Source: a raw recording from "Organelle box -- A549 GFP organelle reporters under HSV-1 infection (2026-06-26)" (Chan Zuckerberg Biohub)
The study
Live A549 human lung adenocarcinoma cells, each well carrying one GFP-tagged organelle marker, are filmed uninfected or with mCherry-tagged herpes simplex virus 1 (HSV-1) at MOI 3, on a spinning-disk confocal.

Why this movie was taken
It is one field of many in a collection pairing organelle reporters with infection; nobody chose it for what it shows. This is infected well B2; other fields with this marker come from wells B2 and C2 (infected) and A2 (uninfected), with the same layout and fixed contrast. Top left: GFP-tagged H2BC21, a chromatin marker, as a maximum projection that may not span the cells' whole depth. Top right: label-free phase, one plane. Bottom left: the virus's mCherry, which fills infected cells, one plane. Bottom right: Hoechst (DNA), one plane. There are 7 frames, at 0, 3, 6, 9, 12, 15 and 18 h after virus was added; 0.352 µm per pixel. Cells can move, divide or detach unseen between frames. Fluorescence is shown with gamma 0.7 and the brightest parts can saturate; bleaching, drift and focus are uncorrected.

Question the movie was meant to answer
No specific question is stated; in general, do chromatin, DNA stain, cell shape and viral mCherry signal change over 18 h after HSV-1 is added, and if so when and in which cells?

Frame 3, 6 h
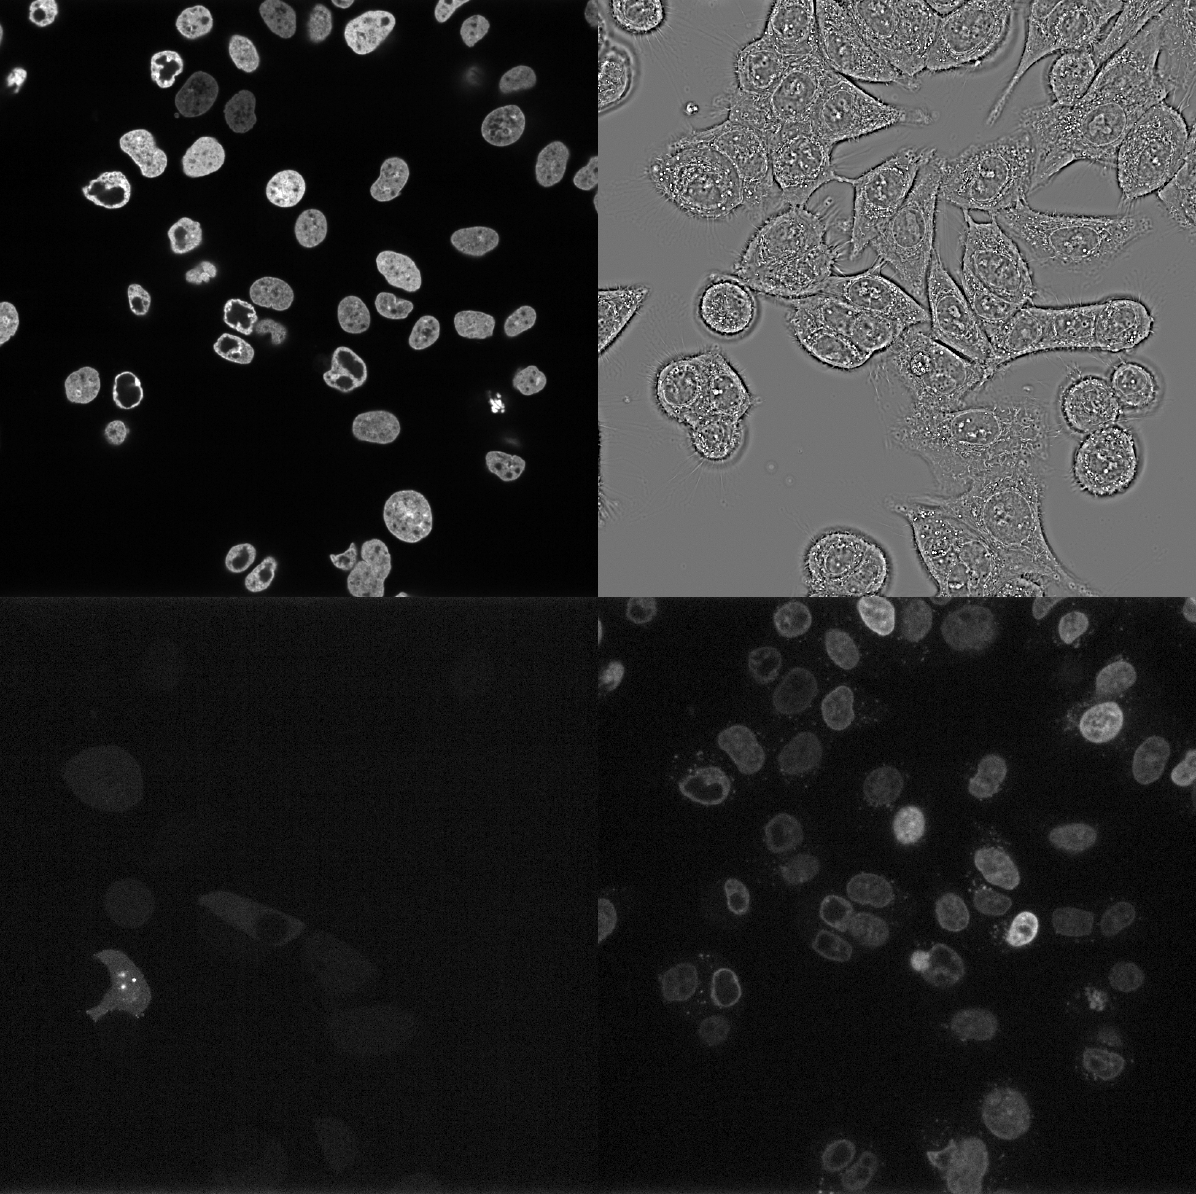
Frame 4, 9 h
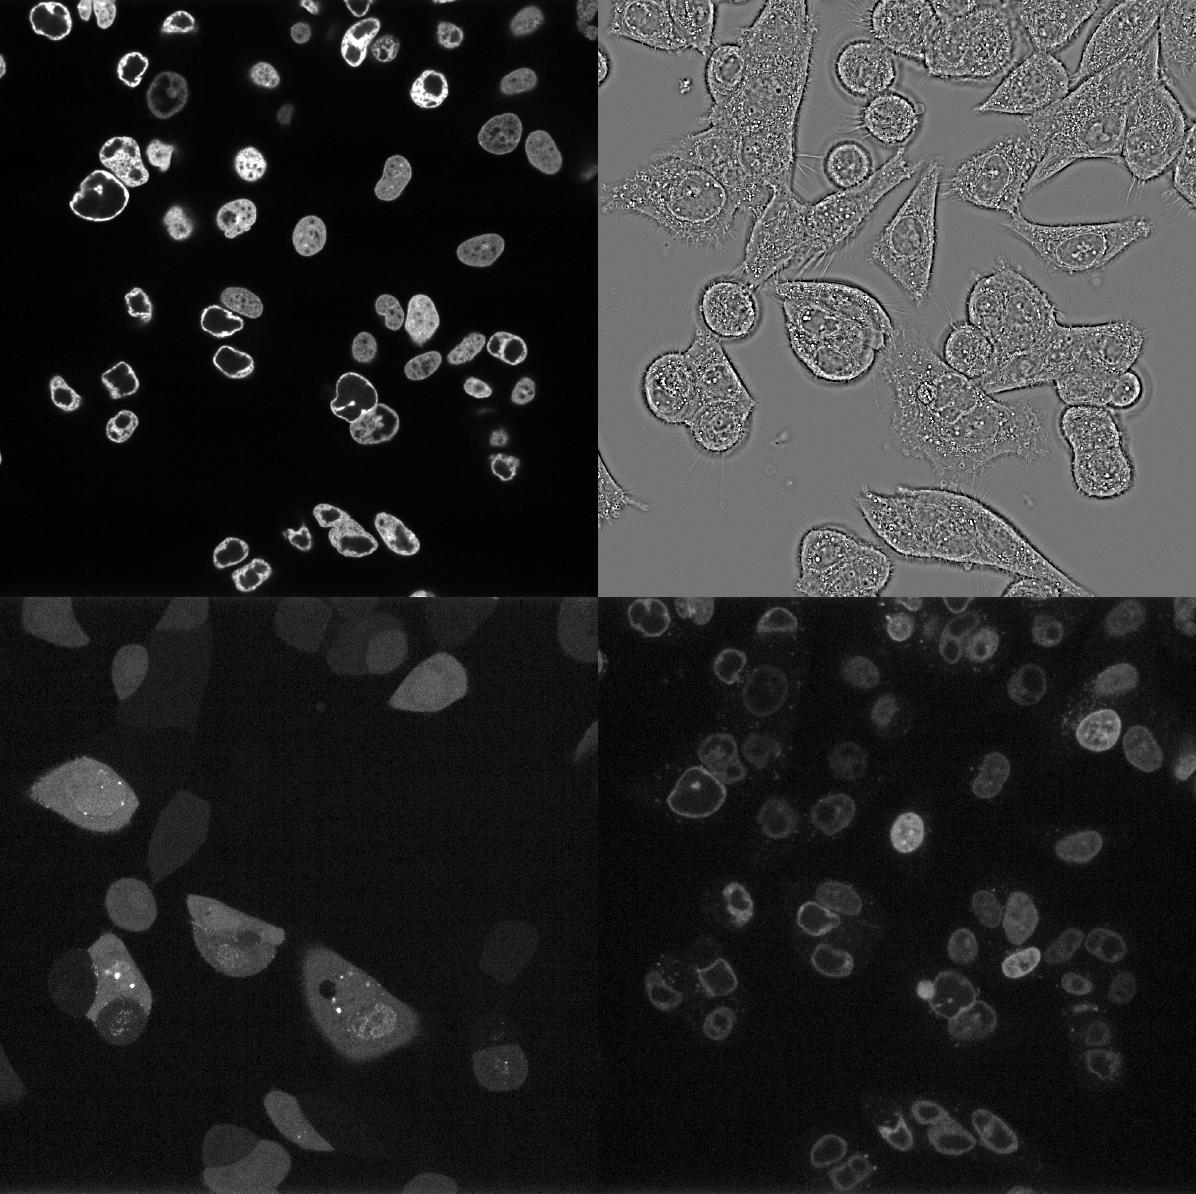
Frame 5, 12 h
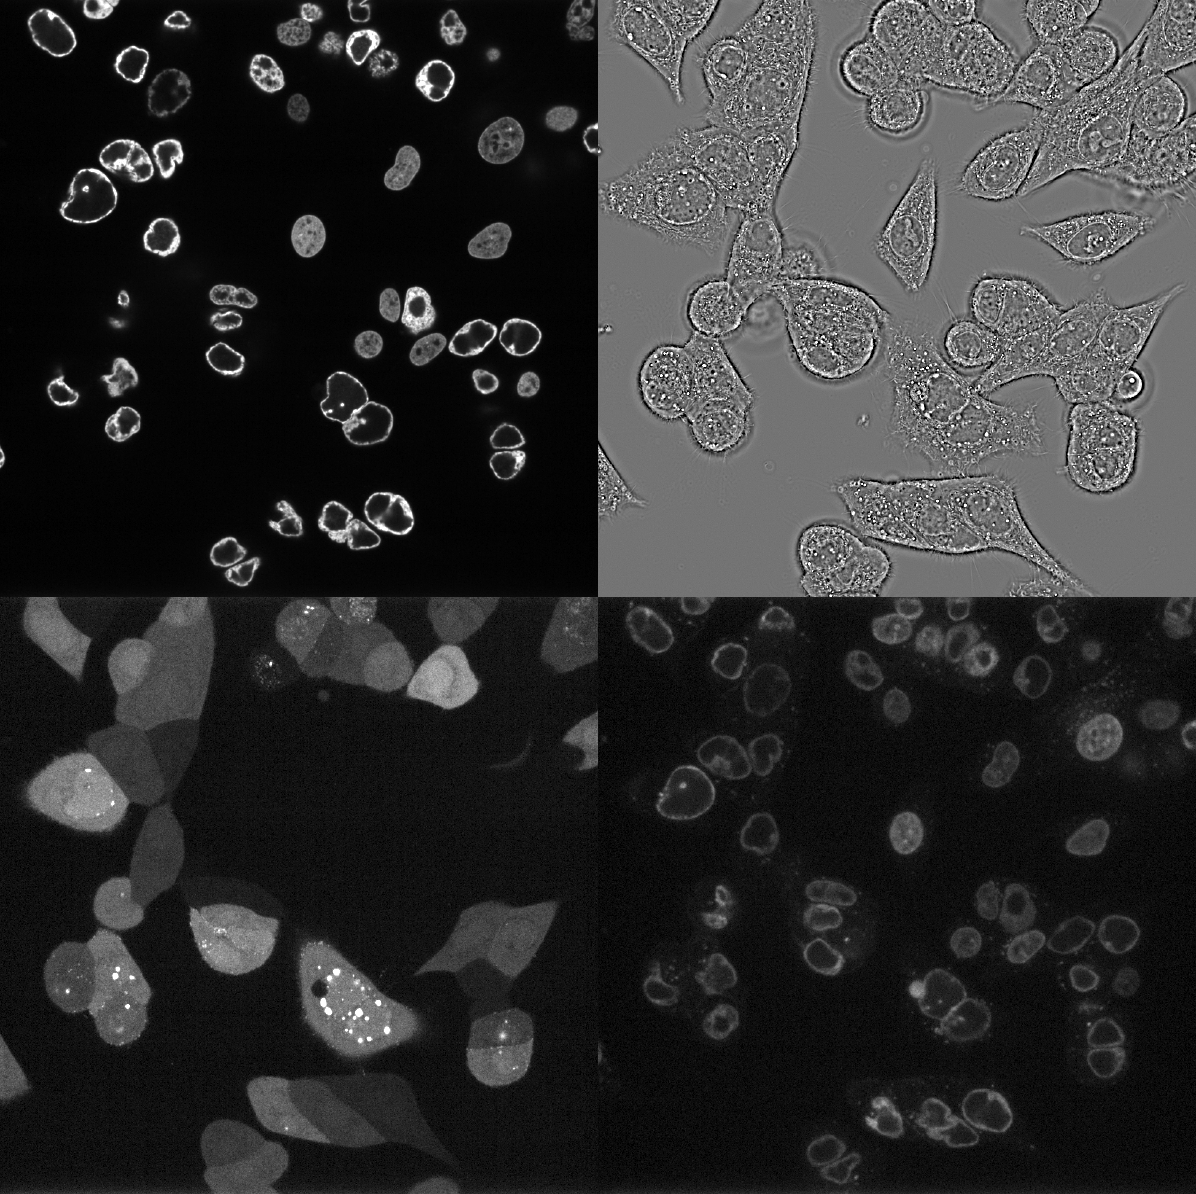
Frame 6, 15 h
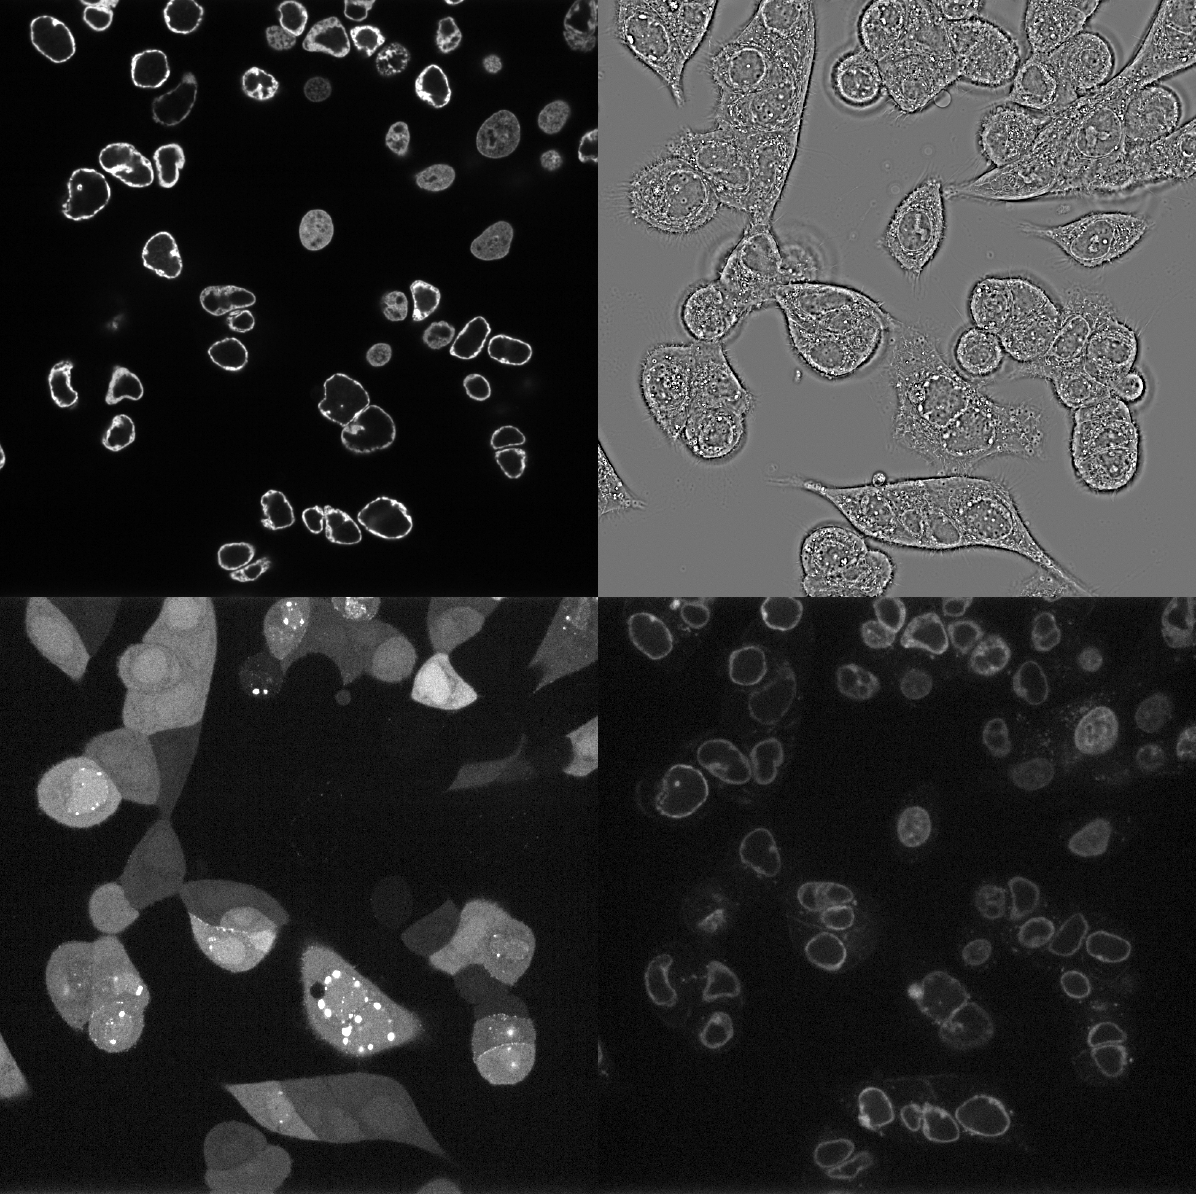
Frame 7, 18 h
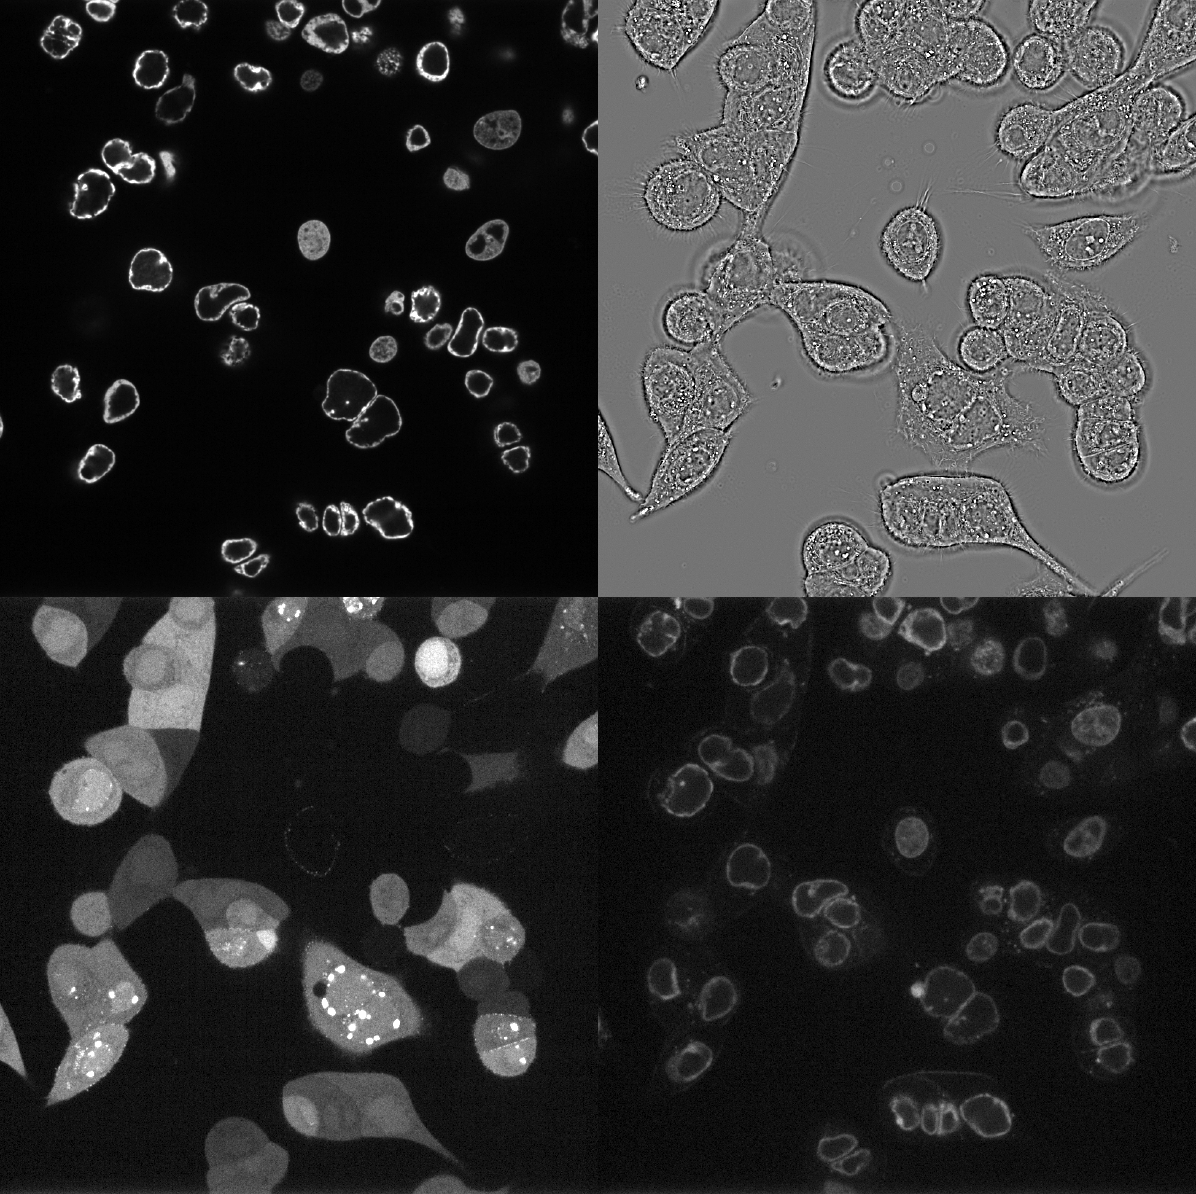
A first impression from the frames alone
Fully remodelled nucleus stays in a cell with almost no viral mCherry for at least 3 h. Seen: the H2BC21 centre opens at 12 h and the nucleus is a shell at 15 and 18 h, yet its cytoplasm stays nearly mCherry-free. Over the same 15-18 h interval an adjacent cell with only mottled chromatin brightens more than tenfold as its chromatin breaks into clumps. The two neighbours thus separate chromatin clearance from reporter expression in opposite ways. Inference: the reporter may switch on late or be silenced, some virus may have lost mCherry, or infection may progress through replication but stall in later gene expression. A cell lying partly outside the single mCherry plane is the main ordinary explanation.

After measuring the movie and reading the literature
Infected-looking nuclei without the virus's red signal
In 2 of about 90 cells whose nuclei had hollowed out as herpes-infected nuclei do, the virus's red marker stayed undetectable or nearly so across 6 hours of frames; why is untested, but a missing or silent marker gene is the likeliest reason.

Two things needed to settle the cause are missing and cannot be run here: a stain for viral proteins, and an mCherry z-stack or a test of the virus stock. What follows is what the pixels show, then inference.

HSV-1 replicates in a growing nuclear compartment that pushes host chromatin to the nuclear edge; live H2B imaging has shown the two together (PMC6832731). Here the virus's mCherry usually accompanies this: the median in hollow nuclei rises from 89 units at 6 h to 916 at 18 h.

The reader's cell is an exception, and it is real. Its nucleus is filled at 9 h, opens at 12 h and remains a shell to 18 h, in both H2BC21 and Hoechst. After matching for glare, nuclear mCherry differs from medium by +2.2, -3.4 and +2.8 units. The last frame is less secure: with a global background it reads 31 units, one distance bin is raised, and cytoplasm beside saturating neighbours reads high. A trace at 18 h is possible.

There is one similar cell in field_C_2_9, from another well, and none in two other infected fields. That makes 2 of 90 rule-called hollow nuclei at 15 h, unchanged in number of cells under looser cut-offs. Controls gave 1 of 543 nucleus-frames, a prophase-like nucleus.

Is it just lag? Of 14 hollow nuclei first seen dim, 12 were brighter one frame later and these 2 were not. One of the 12 rose only from 35 to 74 units, so slow expression exists, and late onset keeps about 20%. Being out of plane is unlikely but not excluded: single-slice Hoechst cuts the nucleus as a ring, yet the record does not say the slices share a depth. The maximum projection of GFP would hide a chamber rather than make one.

The 'opposite neighbour' brightens about tenfold but already has chromatin-free holes at 15 h; it is an ordinary late infection.

I infer, at about 60%, that the infecting virus had a missing, broken or silent mCherry gene. Non-fluorescent revertants of fluorescent constructs (PMC5977239) and a fitness cost of cassettes (PMC5977213) are in print. Described ICP4-positive abortive infections stop before compartments (PMC6570482). What remains new is only a live example in two cells.

Practical message, for these four fields: an mCherry-negative cell is not proven uninfected. Staining for ICP8 and a late protein, and scoring the stock for mCherry-negative plaques, would decide.

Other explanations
1. Late or slow onset beyond 18 h, about 20%. For: a 35-to-74 slow riser exists; a possible trace in the target at 18 h; one more dim hollow nucleus (main, 487,240, 21 units) appears in the last frame under looser rules and cannot be followed. Against: 12 of 14 dim hollow nuclei brightened within one frame.

2. Replication without later gene expression, about 10%. For: chamber with reporter off; target rim stays thick and clumped. Against: mCherry is on in other cells with small chambers, including the neighbour at 15 h, so the reporter does not look strictly late.

3. Cell outside the mCherry plane, about 5%. For: one slice; the record does not say mCherry and Hoechst share a depth. Against: the single-slice Hoechst cuts the same nucleus as a sharp ring, and adjacent cells are well exposed.

4. Not infection (mitosis, dying cell, large nucleolus), about 5%. Against: lasts 6 h, dark in Hoechst; controls give 1 of 543 nucleus-frames, prophase-like.

5. Wrong tracking: low. Target moves 12 and 5 px. The 21 px jump in C_2_9 reflects over-splitting of one nucleus.

Projection or processing: GFP is a maximum projection, which would tend to fill a chamber rather than create one, and single-slice Hoechst shows it too. mCherry is a single slice (rival 3). Compression and gamma do not explain darkness beside neighbours of hundreds of units, but could hide a trace of a few units. Three-hour sampling limits timing.

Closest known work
Nearest: PMC5977239 (opened, passages) states that some earlier fluorescent constructs reverted to non-fluorescent virus, likely by competition from non-fluorescent mutants arising in culture. Same: reporter-negative virus from a tagged stock. Different: virus populations, not a cell followed live. Left as new: only the live pairing of a hollow nucleus with absent reporter, in two cells.

PMC5977213 (opened, passages): after co-inoculation with parental virus, 70% of progeny were non-fluorescent, a fitness cost of cassettes. Different: wild-type virus deliberately added.

PMC6832731 (opened, passages): live H2B-ECFP displaced to the nuclear edge as the EYFP-ICP4 compartment grows. Same chromatin phenotype; different: reporter-positive cells.

PMC10901367 (opened, passages): many neurons express an early reporter without the late one. Different: neurons, no chromatin readout.

PMC6570482 (opened, passages) and PMC5676043 (opened, passages): single-cell variability; ICP4-positive aborted cells in the former stop before replication compartments, unlike here.

PMC9431706 (opened, passages): quiescent HSV-1 genomes with fluorescent cassettes; an analogue for silencing only.

PMC5138200 (opened, passages): limited number of genomes start expression per cell; no hollow reporter-negative nuclei in passages read.

PMC7948757 (opened, passages): two-reporter staging; no such case in passages read.

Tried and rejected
A global background made the 18 h target look weakly positive (31 units); distance matching brought the nucleus to +2.8, though its outermost bin stayed high. The perinuclear ring value of 224 at 18 h is contaminated by the bright neighbour. Cytoplasm patches for field_C_2_9 were discarded: at least two of three lie on texture-free, probably cell-free area. A hollow-looking low-mCherry nucleus at 3 h in field_C_2_9 was seen once, looks lobed, and was not counted. Loosening the rule changed no 15 h cell count. Searches for reporter-negative HSV replication compartments gave no direct report. The 'opposite neighbour' was rejected as a clean dissociation.

